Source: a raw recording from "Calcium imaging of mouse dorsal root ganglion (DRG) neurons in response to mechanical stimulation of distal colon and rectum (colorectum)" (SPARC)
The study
The authors keep mouse colorectum, spinal nerves and DRGs connected ex vivo in warm Krebs solution, apply mechanical and chemical stimuli to the colorectum, and record sensory neurons in thoracolumbar and lumbosacral ganglia.

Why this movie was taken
It is one of many recordings made to find which neurons respond to colorectal stimuli and where they lie. This is the L6 ganglion of mouse 20200825 (zymosan group). The stimulus, inferred from the file name, is probably graded distension (15 to 60 mmHg); onset times are not recorded. VGLUT2 neurons express GCaMP6f (brighter when calcium rises); widefield. Only a small share of a ganglion's neurons serve the colon. Left: fluorescence as deposited, reduced in size. Right: same field, aligned, showing each spot's rise over baseline relative to its surroundings (black none, white 7%), lightly smoothed in space and time; it hides field-wide changes, and movement, focus shifts or debris can light it up. Rings or crescents during tissue shifts are probably dust on the optics. 175 frames, one in 7 of 1225, so brief events can be missed. No time stamps (complete recordings in the series last about 30 to 35 s); scale unknown. The recording may be uneventful.

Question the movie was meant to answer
Do any neurons in this ganglion change calcium during the recording, and if so where and when?

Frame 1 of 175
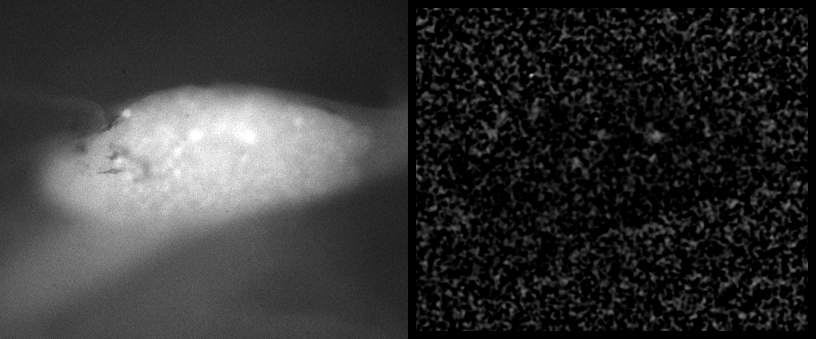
The L6 ganglion is a packed cluster of sensory cell bodies, each the soma of a neuron with one axon that splits, one branch running out to the periphery and the other into the spinal cord. The nerve trunks continue from both ends of the swelling. In a colonic afferent, stretch of the gut wall opens mechanosensitive channels in the ending, spikes travel up the axon, and those that invade the soma open voltage-gated calcium channels there; GCaMP6f reports the calcium that enters, rising quickly and decaying more slowly as the cell clears it. Distension would test which VGLUT2 neurons do this, and zymosan, which in other work sensitises colonic afferents, may have lowered their thresholds.

At present most of the ganglion looks at rest. Its broad glow combines baseline GCaMP6f from many somata, much of it out of focus, and a few somata stand out, probably because they hold more indicator or more resting calcium; brightness alone does not show firing. The change map is mostly noise, with a faint patch over the brightest soma in the middle of the ganglion and a weaker, soma-sized one toward the broad end, between a few bright somata and the dark debris. Either could be a slight calcium elevation or a small shift of a bright cell, and one frame cannot decide.

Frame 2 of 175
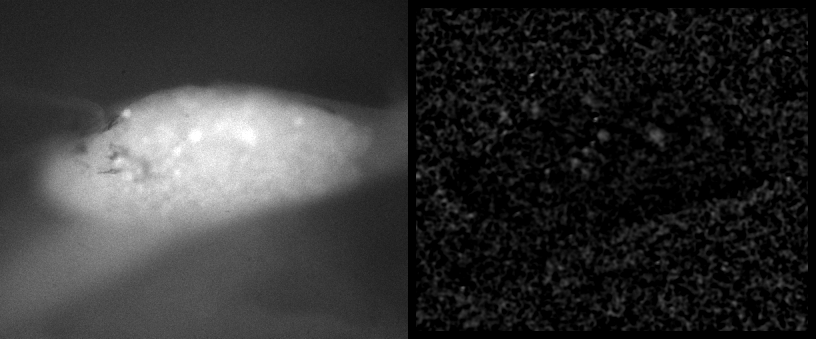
Most of the ganglion still looks at rest, and no soma gains calcium. The faint patch over the brightest soma in the middle of the ganglion is still there, slightly weaker, so it is probably more than single-frame noise, but it does not climb as GCaMP6f would during a burst. Only about 0.2 s has probably passed, if this recording has the usual length.

The soma-sized patch toward the broad end, between the bright somata and the debris, is also dimming. A cell that fired just before the recording began would look like this while it clears its calcium, but two frames cannot show a decay.

Weak patches also lie over a neighbouring bright soma, while a faint band follows the lower margin of the ganglion. A margin has no reason to gain calcium as a line, so the tissue probably sits in a slightly different position or focus from the baseline used for the map, and bright somata would light up for the same reason. A rise confined to one soma, followed by a slower decay, would be better evidence of an afferent responding.

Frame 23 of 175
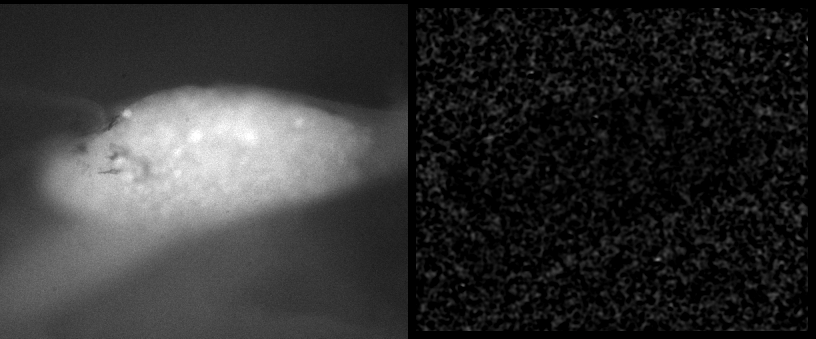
A neuron toward the broad end, between the bright somata and the debris, has probably finished clearing calcium from a burst that began before the recording. Its soma-sized patch is gone by about frame 5, within roughly 1 s if the recording has the usual length, and the decay is over before the tissue moves, so pumps and stores emptying one soma explain it well.

No neuron fires a new detectable burst. The patches over the brightest soma and its bright neighbour sink more slowly toward the noise together with the band along the lower margin, which cannot be a calcium signal, so small changes of position or focus, perhaps with early bleaching, are the likelier cause there.

The main event is mechanical. At about frames 8 to 10 the ganglion shifts by roughly a third of a soma's width and stays there through frame 23. In another L6 recording of this series, named as distension, the ganglion also shifts at about frame 8, so this could be the gut's first pressure step pulling through the nerve. If so, that step has not yet raised somatic calcium detectably in the neurons in view.

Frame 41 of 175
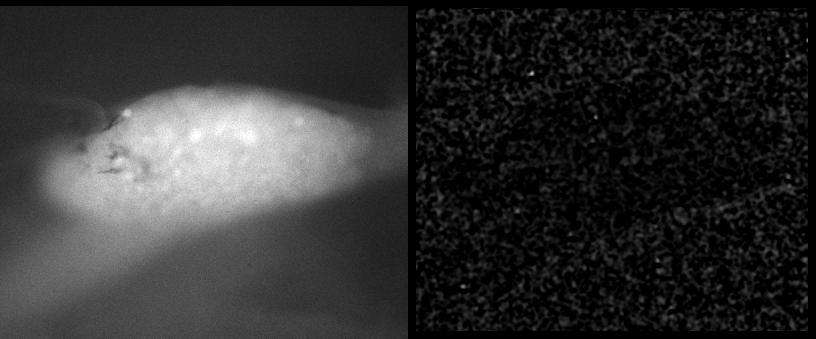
The neuron toward the broad end, between the bright somata and the debris, has probably fired a short burst. A soma-sized patch rises there at frames 32 to 33, is strongest at 34 and is lost by about 37, so spikes admitted calcium for a fraction of a second and the cell cleared it within about 1 s, if the recording has the usual length. Its neighbours do not share the rise, which favours calcium in one soma.

The burst falls as the ganglion returns from its held displacement, mostly at frames 32 to 34. It could therefore be a response to release of stretch, an effect of the movement on the soma or axon, or spontaneous firing that happened to coincide; one burst cannot separate these. The displacement had lasted about 24 frames, roughly 4 to 5 s. In an earlier study using this preparation, each distension step lasted 5 s (PMC6513768), so a pressure step applied and released is a good candidate.

The lower-margin band brightens weakly again after the return, and at frame 41 the ganglion jumps once more, further than before. No other soma responds detectably.

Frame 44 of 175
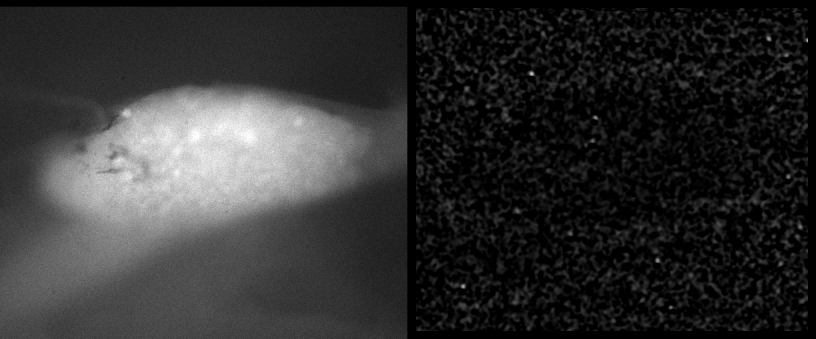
The ganglion's neurons remain quiet over this short interval, about half a second if the recording has the usual length. No soma gains calcium, and the brightest cells in the middle of the ganglion stay at the level of the noise.

The ganglion holds, and slightly extends, the position it jumped to at frame 41. The band along the lower margin fades because the tissue has left its previous position, not because a movement has reversed. The pinpoint signals scattered over the field sharpen meanwhile. They are smaller than the somata and several lie outside the ganglion, so they are probably specks fixed to the camera or optics, exposed because the tissue has moved past them.

A second distension step pulling through the nerve would explain such an abrupt, sustained shift, although pressure is not recorded here. So far no afferent in view has fired strongly enough to raise its somatic calcium detectably.

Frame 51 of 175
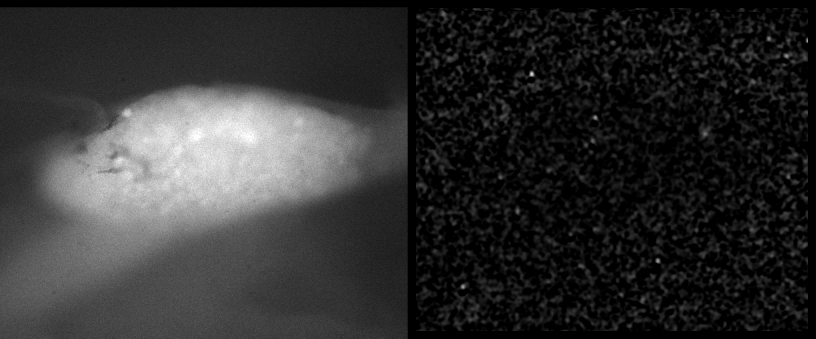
A single neuron in the ganglion has probably begun to respond. A small patch just beside the bright soma near one tapering end of the ganglion rises from the noise at about frame 46, is clear by frame 47, near its top from frame 49, and still there now. That is a rise over roughly half a second, held about as long again, if the recording has the usual length. It fits spikes reaching one soma and admitting calcium faster than pumps and stores clear it.

The rise is only about 2% over its surroundings, perhaps because few spikes arrived or because out-of-focus neighbours dilute the signal. A faint extension toward the bright soma could be part of the cell, its axon or scattered light.

The ganglion has been displaced since frame 41 and barely moves while this patch rises, and the margins and brightest somata show no matching change, so movement is a poor explanation. The firing begins about 1 s after the shift. If that shift is a distension step, this could be an afferent recruited during maintained stretch, but one event could equally be spontaneous.

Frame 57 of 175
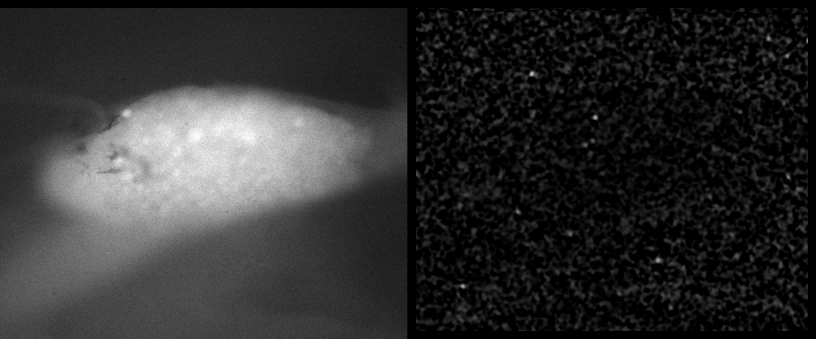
The neuron that had probably responded near the tapering end of the ganglion has returned to baseline. Its signal stays near its top to about frame 52 or 53, drops at 54 and is lost in the noise by about 57, so the whole event lasted roughly 1.5 to 2 s, if the recording has the usual length. Calcium entry must have stopped by then, letting pumps, stores and mitochondria clear the load, although the signal is too weak to tell whether the fall was slower than the rise.

The ganglion keeps its displaced position throughout, so the fall is not the tissue moving back, and a change of calcium in one cell becomes the better reading. The firing stopped while the displacement was still held. If the shift marks distension, an adapting afferent could behave this way, but so could a spontaneous burst; a repeat at the same spot would help.

No other soma gains calcium. The pinpoint signals that persist stay fixed and cell-free, as before.

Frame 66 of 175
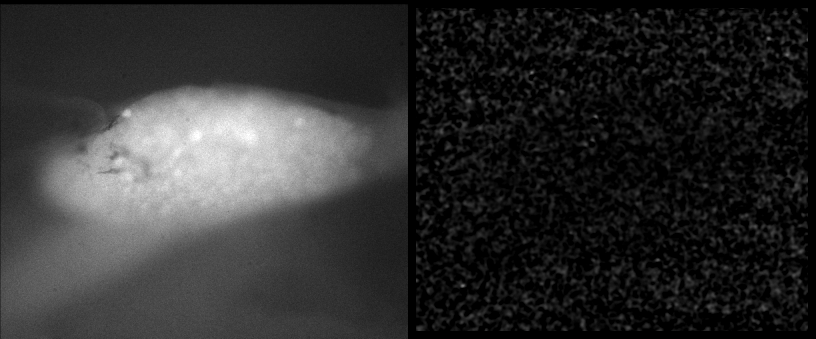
The ganglion's neurons stay quiet for roughly another 1.5 to 2 s, if the recording has the usual length. The neuron that probably responded near the tapering end does not fire detectably again, and no other soma gains calcium, so its brief event remains unrepeated and cannot yet be tied to the gut.

The ganglion begins to return from the displacement it has held since frame 41, a hold of about 25 frames or roughly 4 to 5 s. The pinpoint signals, including those outside the ganglion, hold steady until about frame 63, weaken by 65 and fade sharply together at 66, as the tissue slips back against specks fixed on the camera or optics. Separate neurons would not clear calcium in such unison.

The bright somata and lower margin show no large change, so a shift corrected by the alignment need not mimic firing. An abrupt pull, held and released, is what a timed distension step acting through the nerve would give; bath flow is less likely to keep such a schedule.

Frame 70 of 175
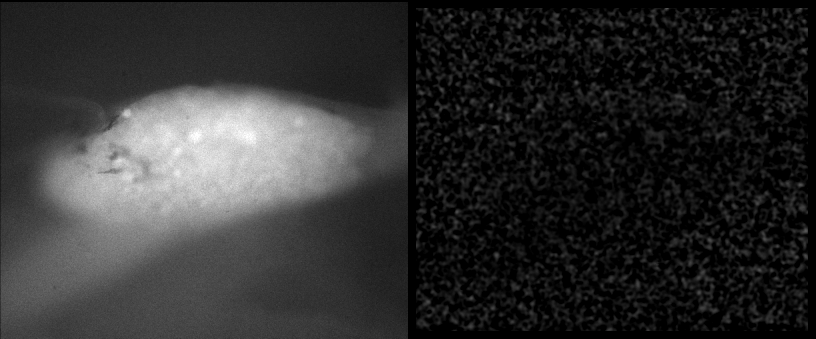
The ganglion's neurons stay quiet for roughly another 0.6 s, if the recording has the usual length. No soma shows a rise that stands clear of the noise, and the neuron near the tapering end that probably fired earlier does not fire detectably again.

The ganglion completes its return over these frames, and the last pinpoint signals are gone by about frame 68, as expected when the tissue slides back relative to fixed specks. By frame 70 a very faint haze lies along the upper part of the ganglion, with a weak patch near the brightest soma in the middle. Both are barely above the flicker. A haze shared by a margin and a bright cell fits a small change of position or focus better than spikes reaching one soma, though a slight calcium rise there cannot be excluded until it grows or fades.

If the held displacement was a distension step, its release has not been followed by a detectable somatic response.

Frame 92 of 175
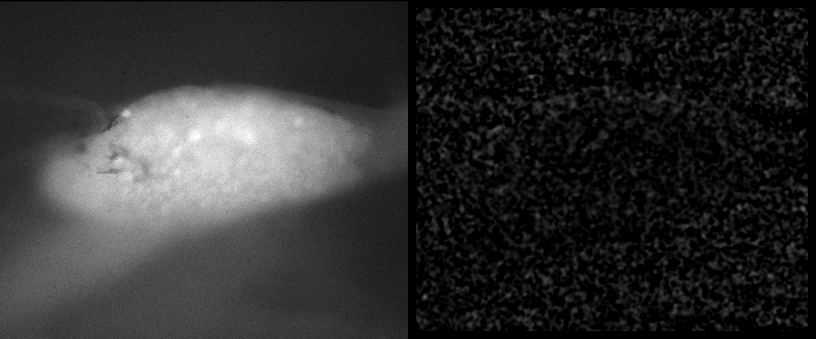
The neuron toward the broad end, between the bright somata and the debris, has very probably fired again. A soma-sized patch rises there from about frame 73, is strongest at 77 to 78 and is lost by about 83, so the event lasted about 1.5 to 2 s, if the recording has the usual length. Its step-like climb suggests more than one group of spikes adding to the load. A burst at frame 34 lit the same spot, and the ganglion holds still through this one, so calcium entering one soma is the best reading.

A second neuron, just inside the lower margin about midway along the ganglion, probably fires more weakly. A compact, soma-sized patch appears there at frame 83, peaks at 84 to 85 at roughly 2% over its surroundings, and fades by about 88 while the margin around it stays quiet.

By frame 92 a faint line follows the upper margin, with weak patches near the debris, which fits slight movement. Neither neuron's burst coincides with a visible shift of the ganglion. They fire at different times, which looks more like sporadic firing than shared recruitment, though small pressure changes could go unseen.

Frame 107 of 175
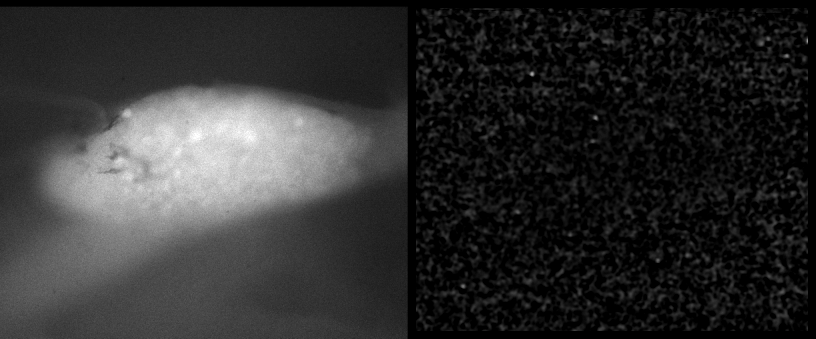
The neuron just inside the lower margin, midway along the ganglion, has probably fired another short burst. A compact, soma-sized patch there rises at frame 97, is strongest at 98 to 99 and fades by about 102, roughly 1 s if the recording has the usual length. It matches the weaker patch of frame 85 in place, size and time course, as a few spikes admitting calcium that the cell soon clears would do. The fixed specks also brighten slightly at 99, because the ganglion drifted a little at about frame 94, but the rest of the lower margin stays dark, so movement explains the patch less well.

The faint line along the upper margin persists to about frame 105 and is lost at 107, when the ganglion starts to shift abruptly and the specks sharpen. This supports tissue position, not calcium, as its cause.

The broad-end and tapering-end neurons do not repeat detectably, and no soma shows sustained firing. This burst came before the new shift, so it was not driven by it.

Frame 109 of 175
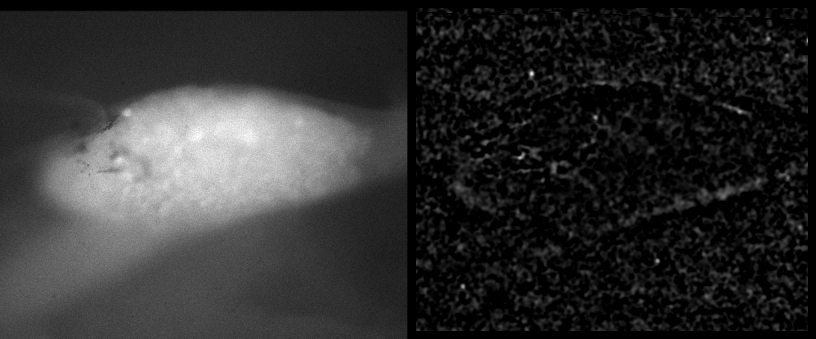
The ganglion is being moved, more strongly than at any earlier point, and no neuron can be shown to fire during it. The shift began at frame 107 and reaches about one soma's width by 108. Signal appears along the lower margin and around the broad end at frame 108, then strengthens and spreads to the upper margin and the debris by 109. Debris holds no calcium, and spikes would fill round somata rather than trace outlines. The bright somata in the upper ganglion lose contrast at the same moment, so the tissue has also tilted or changed focus, which alignment cannot undo.

A patch beside the debris grows over the same frames, but its neighbours light up with it, and the broad-end neuron's own position, just next to it, stays dark, so it is not a repeat.

Such a quick displacement fits distension pulling on the attached nerve. The companion recording of this ganglion at another focal depth shifts at the same frames, and several of its somata brighten as it does, though pressure is logged in neither. Rounded signals outlasting the movement would be the evidence for recruited afferents here.

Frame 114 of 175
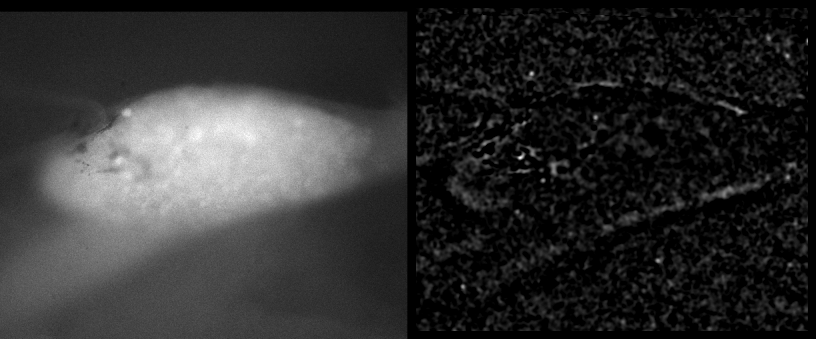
The ganglion stays displaced for roughly another second, if the recording has the usual length, and no neuron can be shown to fire. The outline signals strengthen to about frame 113, then hold. The lower band now extends faintly along the border of the attached nerve trunk. Ganglion and nerve therefore seem to move together and hold a new position, as a sustained pull from distension might cause.

The patch beside the debris has become a partial ring around a dark centre. GCaMP6f is largely excluded from the nucleus, so an active soma could look like this, but the ring grows in step with the crescents on the debris, so an offset cell edge is more likely. The broad-end neuron lies beside it, not within it, and stays dark, so the ring does not weaken the case for that cell.

A very faint patch appears near the earlier responder at the tapering end. The adjacent bright soma is losing focus and would spread light there, so this is not yet a response. Small calcium rises could now be masked.

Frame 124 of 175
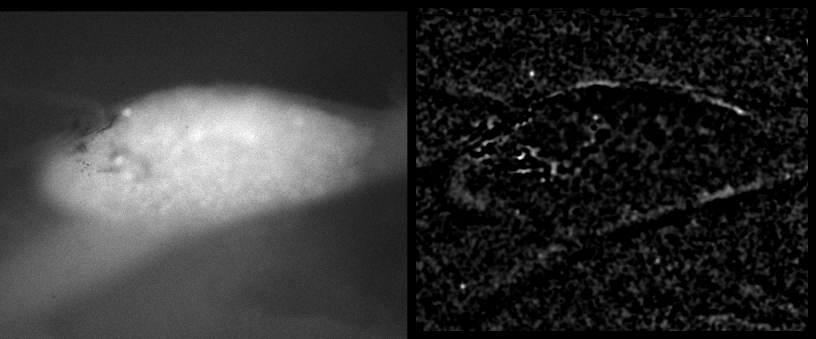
The ganglion stays displaced for roughly another 2 s, if the recording has the usual length, and near the end one neuron probably begins to fire. The cell just inside the lower margin, midway along, shows a faint rise at its usual place from frame 123 to 124. It starts well after the shift and while the ganglion's position is steady, so spikes loading that soma are a reasonable guess, but the signal is still weak and close to a bright margin.

Elsewhere the outlines neither decay, as a calcium load cleared by pumps and stores would, nor reverse. The upper margin toward the tapering end becomes a more continuous line by about frames 121 to 122. The partial ring and debris crescents persist together, so an offset cell edge remains the likely cause of the ring. The whole field, including tissue-free background, brightens slightly at about frame 118, so that is illumination rather than neurons.

A faint patch stays near the first responder at the tapering end. Blur from the adjacent bright soma would give the same, so renewed firing there is possible but not shown.

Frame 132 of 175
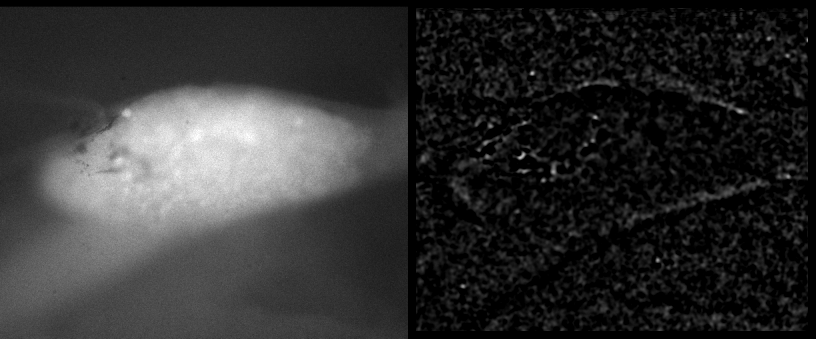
The neuron just inside the lower margin, about midway along the ganglion, has very probably fired a short burst at the place that lit up near frames 85 and 99. Its signal was already rising at 124, is strongest at 127 to 128 and fades through 132, so the event lasted about 1.5 to 2 s, if the recording has the usual length. The ganglion's position is steady while the signal rises, and the margins on either side barely change, which favours calcium entering one soma and being cleared. The repeats strengthen the case for that cell, although its closeness to a movement-sensitive edge keeps some doubt. It fires late in the held displacement, not at its start, so it is not a simple onset response to stretch; delayed recruitment or spontaneous firing both fit.

Then, by frame 132, the ganglion partly relaxes from its displaced position: the margins, debris crescents and partial ring all weaken together as the aligned image's edge steps. That shared fall supports reading the ring as an offset cell edge, not sustained calcium. Release of a distension step is the likeliest cause, given how suddenly it moves.

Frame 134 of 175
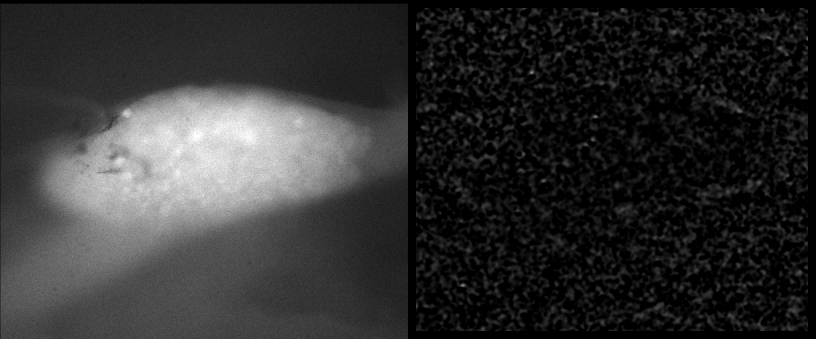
The ganglion has nearly completed its return to its earlier position, within roughly 0.4 s if the recording has the usual length. The margins, debris crescents and partial ring fade together through frame 133 and are almost gone by 134, leaving only weak traces of the lower and upper margins toward the tapering end. A soma that had been firing would keep some calcium while its pumps and stores cleared it, but the ring vanishes in step with the debris, so it was almost certainly an offset cell edge.

The displacement therefore lasted about 25 frames, roughly 4 to 5 s, and reversed as quickly as it began. The holds at frames 8 to 32 and 41 to 65 were about as long but smaller. Growing pulls of equal length fit stepped distension, delivered in 5-s steps in an earlier study (PMC6513768), better than drift or handling.

A faint, soma-sized patch strengthens at 134 where the lower-margin neuron lies. That cell had not fully cleared its last burst, so a few new spikes may be reloading it, but the rise is too small to call yet.

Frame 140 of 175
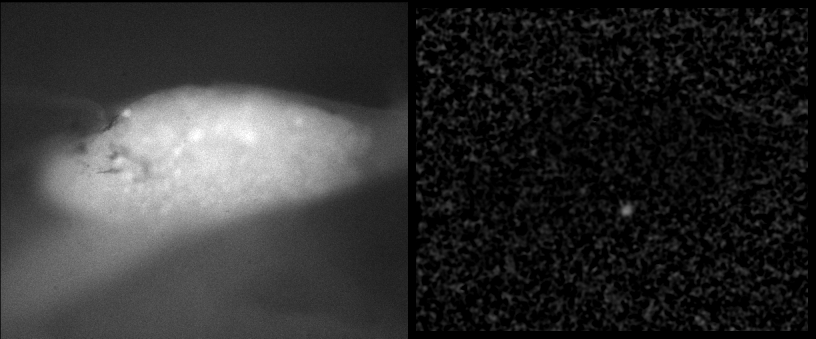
The neuron just inside the lower margin, about midway along the ganglion, is now very probably firing, and it is the clearest responder so far. The faint patch at frame 134 grows into a compact, soma-sized signal by 136, wavers slightly at 137, and is strongest at 139 to 140. Calcium has therefore kept building, or been topped up, for about 1 s if the recording has the usual length, which suggests spikes arriving faster than the soma can clear the load.

The lower margin's remaining trace fades as this soma brightens, and the debris stays dark, so tissue movement is now a poor explanation. A faint upper-margin line shows that slight displacement persists there. The signal lies about where the bursts near frames 85, 99 and 127 appeared, which strengthens the reading of those as the same cell.

This firing builds just after the ganglion moved back. A response to a changing stretch is possible, but so is repeated spontaneous bursting, since its earlier bursts at 85 and 99 came with no comparable shift. No other soma joins in.

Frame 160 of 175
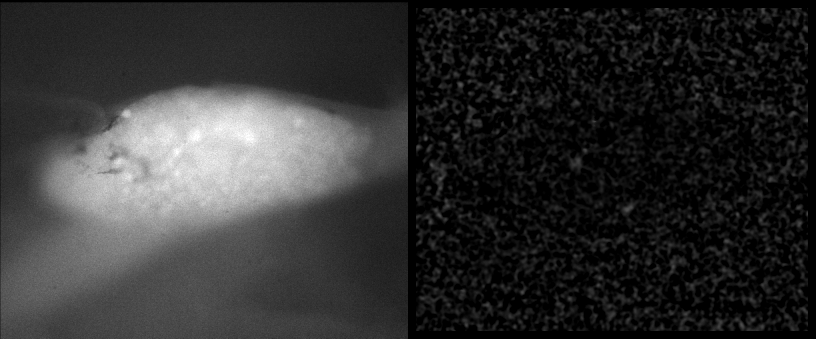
The neuron just inside the lower margin has fired a second, stronger bout on top of the first, and this is the clearest response of the recording. Its signal holds or dips slightly to frame 143, climbs to its highest level by about 147, roughly 6% over its surroundings, and is still near it at 150. It then falls by 153, is faint by 157 and lingers a little above baseline at 160. More spikes probably arrived before the earlier calcium had cleared, so the loads summed; once firing slowed or stopped, pumps and stores removed most of the load over about 1.5 s, if the recording has the usual length, leaving a weak tail.

The margins and debris stay dark at the peak, and the ganglion keeps a steady position, so movement cannot readily explain it. The episode since frame 134 has lasted about 5 s. It follows the end of the last displacement, so if that displacement marked distension, maintained stretch did not drive this firing; an after-discharge or spontaneous bursting fits better.

At 160 a faint patch appears at the broad-end neuron's place, with a trace along the broad end's margin, so slight movement is possible and it is not yet a response.

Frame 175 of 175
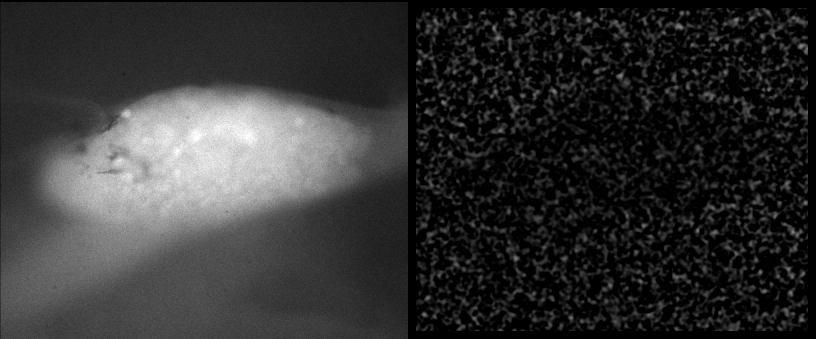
The neuron toward the broad end, between the bright somata and the debris, has very probably fired another short burst. Its faint patch at frame 160 becomes compact and bright at 162 to 163, fades by 165 and is nearly gone by 167, roughly 1 to 1.5 s if the recording has the usual length. The trace along the broad end's margin weakens as the soma brightens and the debris stays dark, so calcium entering one cell and being cleared explains this better than movement. It lit the same spot near frames 34 and 77, which makes this cell a convincing repeat responder.

The lower-margin neuron finishes clearing its calcium by about 166, and no soma fires detectably afterwards, although the final frame is noisier.

The recording therefore ends with the lower-margin neuron the clearest responder, the broad-end cell a good second, and the one near the tapering end a single event, during a held displacement. They fired at different times. The broad-end and lower-margin cells also fired while the ganglion was still, which fits spontaneous activity at least as well as different afferent thresholds; without logged pressure, none can be assigned to the colorectum.

